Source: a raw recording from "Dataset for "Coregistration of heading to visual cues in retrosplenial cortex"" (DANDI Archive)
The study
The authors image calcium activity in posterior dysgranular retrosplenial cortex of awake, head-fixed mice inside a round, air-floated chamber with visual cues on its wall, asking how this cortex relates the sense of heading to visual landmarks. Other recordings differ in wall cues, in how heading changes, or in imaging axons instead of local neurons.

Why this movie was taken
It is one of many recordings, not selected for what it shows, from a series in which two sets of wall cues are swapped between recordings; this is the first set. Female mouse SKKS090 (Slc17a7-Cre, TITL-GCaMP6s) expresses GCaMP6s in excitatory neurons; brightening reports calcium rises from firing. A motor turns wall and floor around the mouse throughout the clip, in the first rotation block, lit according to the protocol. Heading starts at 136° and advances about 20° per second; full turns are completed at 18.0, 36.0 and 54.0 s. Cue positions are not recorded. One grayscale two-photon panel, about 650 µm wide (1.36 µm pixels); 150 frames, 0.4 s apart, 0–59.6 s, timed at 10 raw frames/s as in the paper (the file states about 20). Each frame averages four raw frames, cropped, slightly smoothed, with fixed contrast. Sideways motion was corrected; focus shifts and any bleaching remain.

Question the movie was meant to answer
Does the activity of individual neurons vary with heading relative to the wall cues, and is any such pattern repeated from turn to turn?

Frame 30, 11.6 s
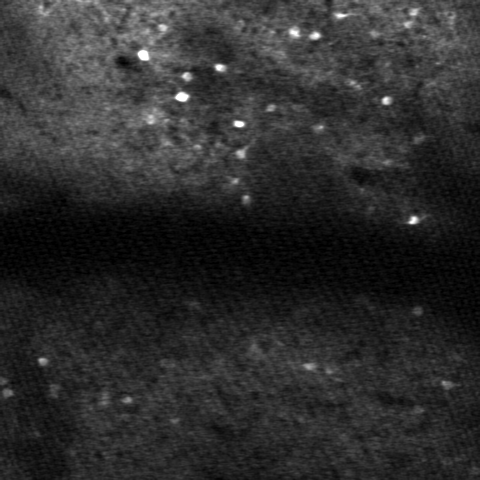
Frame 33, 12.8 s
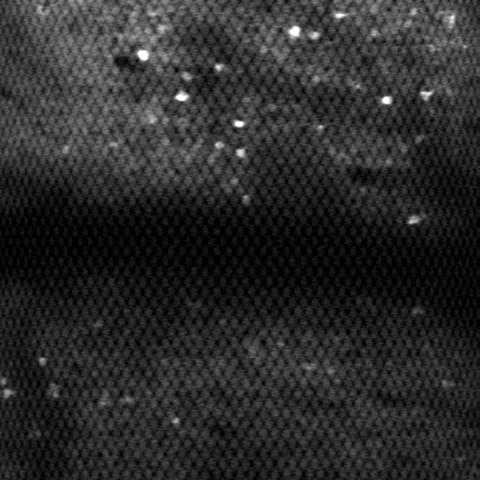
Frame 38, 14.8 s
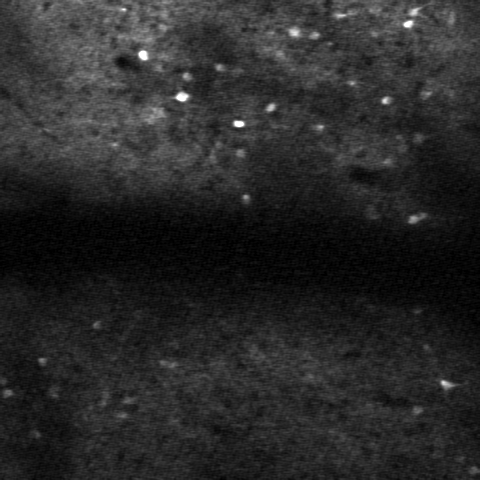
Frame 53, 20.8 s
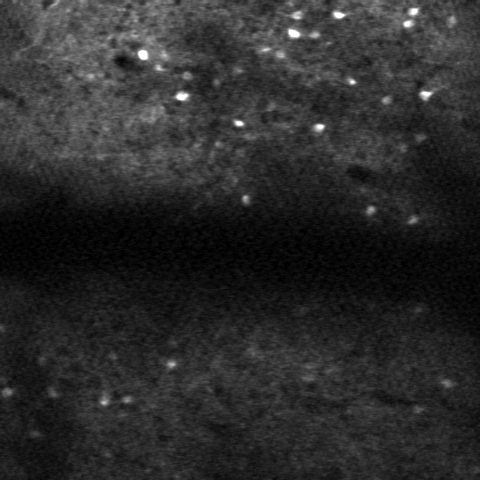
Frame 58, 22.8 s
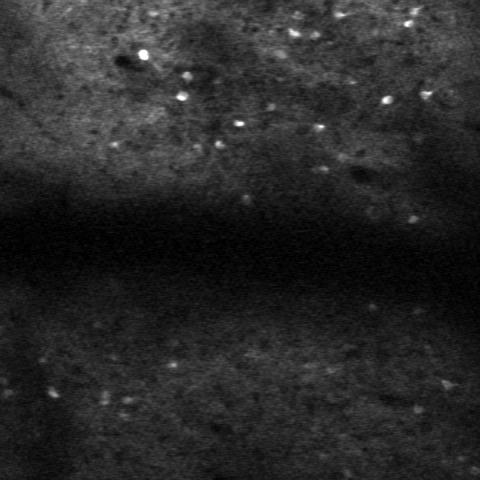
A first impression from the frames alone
Scattered excitatory neurons rise at the same phase, just after 0°, on successive turns. Seen: the thin-process soma rises at 11.6 and again at 29.6 s, the distant soma with a short process is bright at 12.8 and 30.4 s, and the small soma across the shadow appears near 12.8, 30 and 49.2 s. These cells lie hundreds of micrometres apart, on both sides of the shadow. The notes report that ten somata share this phase beyond time-shifted controls. A single population phase is unlike an even set of head-direction preferences, which would tile the turn. Inference: a salient view, or a cue-triggered change in arousal or running, may drive the group together. A small turn-locked tissue movement is not excluded.

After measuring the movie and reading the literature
Brain cells flare together at one heading
As the chamber turned around a mouse, 10 of 122 measured nerve cells brightened just after the zero heading on all three turns of a one-minute clip, but the effect disappears when the field-wide brightening is subtracted, and none of three recordings with the same type of wall shared that heading.

Two limits come first. The tests that would settle the cause (running, pupil, cue shift, darkness, more turns) cannot be run on this clip, and the control that could be run, removing field brightness and a slow trend, came out against an independent shared tuning: the largest cluster falls from 12 cells to 3 and the repeating pattern goes.

The observation itself holds. Three named excitatory neurons do brighten just after 0°, near 12.4, 30 and 48.4 s, though the third peak of the thin-process cell and the second of the cell across the shadow are small. In the whole field, 10 of 122 cells rise on all three turns at heading 0°, against 0 or 1 at headings well away from it. Twelve of the 17-18 reliable cells share a 32° window, more than when whole turns are shifted with synchrony kept. Cells chosen on one turn are more active at this phase on another in six of six comparisons, three of them below 0.05. Searching all phases, the pattern repeats best at 0°, with p 0.035. The first turn carries much of this: turns 1 and 2 alone are not reliable as a population.

The reading as one population phase is only partly right. Six field-wide bursts fall near two opposite headings, about 20° and 200°, with different cells, and one expected burst near 39 s is missing. Only the 20° group has recurring members. Neuropil rises with the bursts. Its removal may erase real input as well as global state, so the two cannot be separated here.

Movement is not a sufficient cause: residual shifts are tiny and removing template similarity leaves 12 cells, but no depth record exists. Frame averaging cannot make single somas rise for seconds. Interference falls near the phase but after the onsets; dropping those frames is borderline. The excerpt is the main danger, because three turns of a long recording can look locked by chance.

None of three recordings with the same type of wall shares the phase. One has a repeating pattern at 104°. The same mouse with a single cue shows strong bursts, mostly at 280-300°, on some turns only.

I favour a state or behaviour event, perhaps triggered by a view, at about 55%; landmark coding and chance alignment remain. The source paper already notes moderate over-representation near a single cue, and others report landmark-aligned and locomotion-modulated retrosplenial neurons. What is left as new is one instance.

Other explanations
1. Landmark or heading coding with preferences crowded near one view (about 25%). For: the same cells recur beyond a synchrony-preserving null; the source paper states a moderate excess near 0° with a single cue. Against: it vanishes after brightness and trend removal; turns 1-2 alone are unreliable; 0 of 3 comparable movies share the phase.

2. Chance alignment of a roughly 9 s state rhythm with an 18 s turn over only three turns (about 15%). For: bursts about 9 s apart; population mean not significantly locked; bursts also occur in the movie where the chamber stopped; phase-searched p is only 0.035 before correction for five rotating movies. Against: cells recur at the 20° pole and not at the opposite one.

3. Platform-locked mechanical event (under 5%; would also act through behaviour). For: recorded advance is 28° per 1.5 s crossing 0° on all three turns, against about 30. Against: similar unevenness occurs in other movies without clustering, so it may be tracker nonlinearity.

4. Focus or movement as the whole cause (under 5%). Against: dF/F up to 3 with calcium-like decay; residual shifts under 0.3 px and not turn-locked; 12 cells remain after removing template similarity (p 0.013). For: template similarity dips at 12.4 and 50.4 s, not at 30 s. No depth stack exists to test this fully.

5. Interference, averaging or registration. Four-frame averaging and rigid shifts cannot make isolated somas rise for seconds. Interference is filtered and follows the onsets, but the frame-dropping test is borderline (p 0.067). Excerpting matters most: 600 of 7550 raw frames give three turns, which could make chance look like locking.

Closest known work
PMC10082791 (opened): nearest; same experiment. Same: excess of responses near one heading, landmark cells. Differs: pooled single-cue statement, not one four-quadrant recording with field-wide bursts.

PMC7064342 (opened, passages): most task-engaged dysgranular retrosplenial neurons align to a visual landmark and combine visual and motor input supralinearly. Differs: rewarded linear virtual track.

PMC7438634 (opened, passages): caudal retrosplenial neurons respond to stimulus position and are modulated by locomotion in dark and light. Differs: gratings, no rotation.

PMC10060160 (opened, passages): total activity of thalamic head-direction cells ("network gain") varies, especially with cue conflict. Differs: thalamus, cue shifts.

PMC10932540, PMC8823706, PMC11399390: search openings only, not opened.

Left as new: only this instance, 10 of 122 cells over three turns in one recording.

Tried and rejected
Interference as cause: filtered, unfiltered or frames dropped; clustering persists (p 0.013, 0.04) or is borderline (0.067).
Residual shift: not turn-locked (p 0.18, 0.56).
Bleaching or slow trend: 12 cells remain after linear detrending or high-pass.
Different turn start, rise-only signal, no neuropil subtraction: 11, 15, 13 cells.
Time-rolled copies of the removed regressors leave 10 cells (p 0.013), so removal of variance alone is not the reason for the loss.
Membership overlap by hypergeometric test (p 0.004-0.018) ignores unequal event rates; replaced by cross-validation.
Two repeating opposite groups: tested and rejected.
Same phase in comparable movies: 0 of 3.

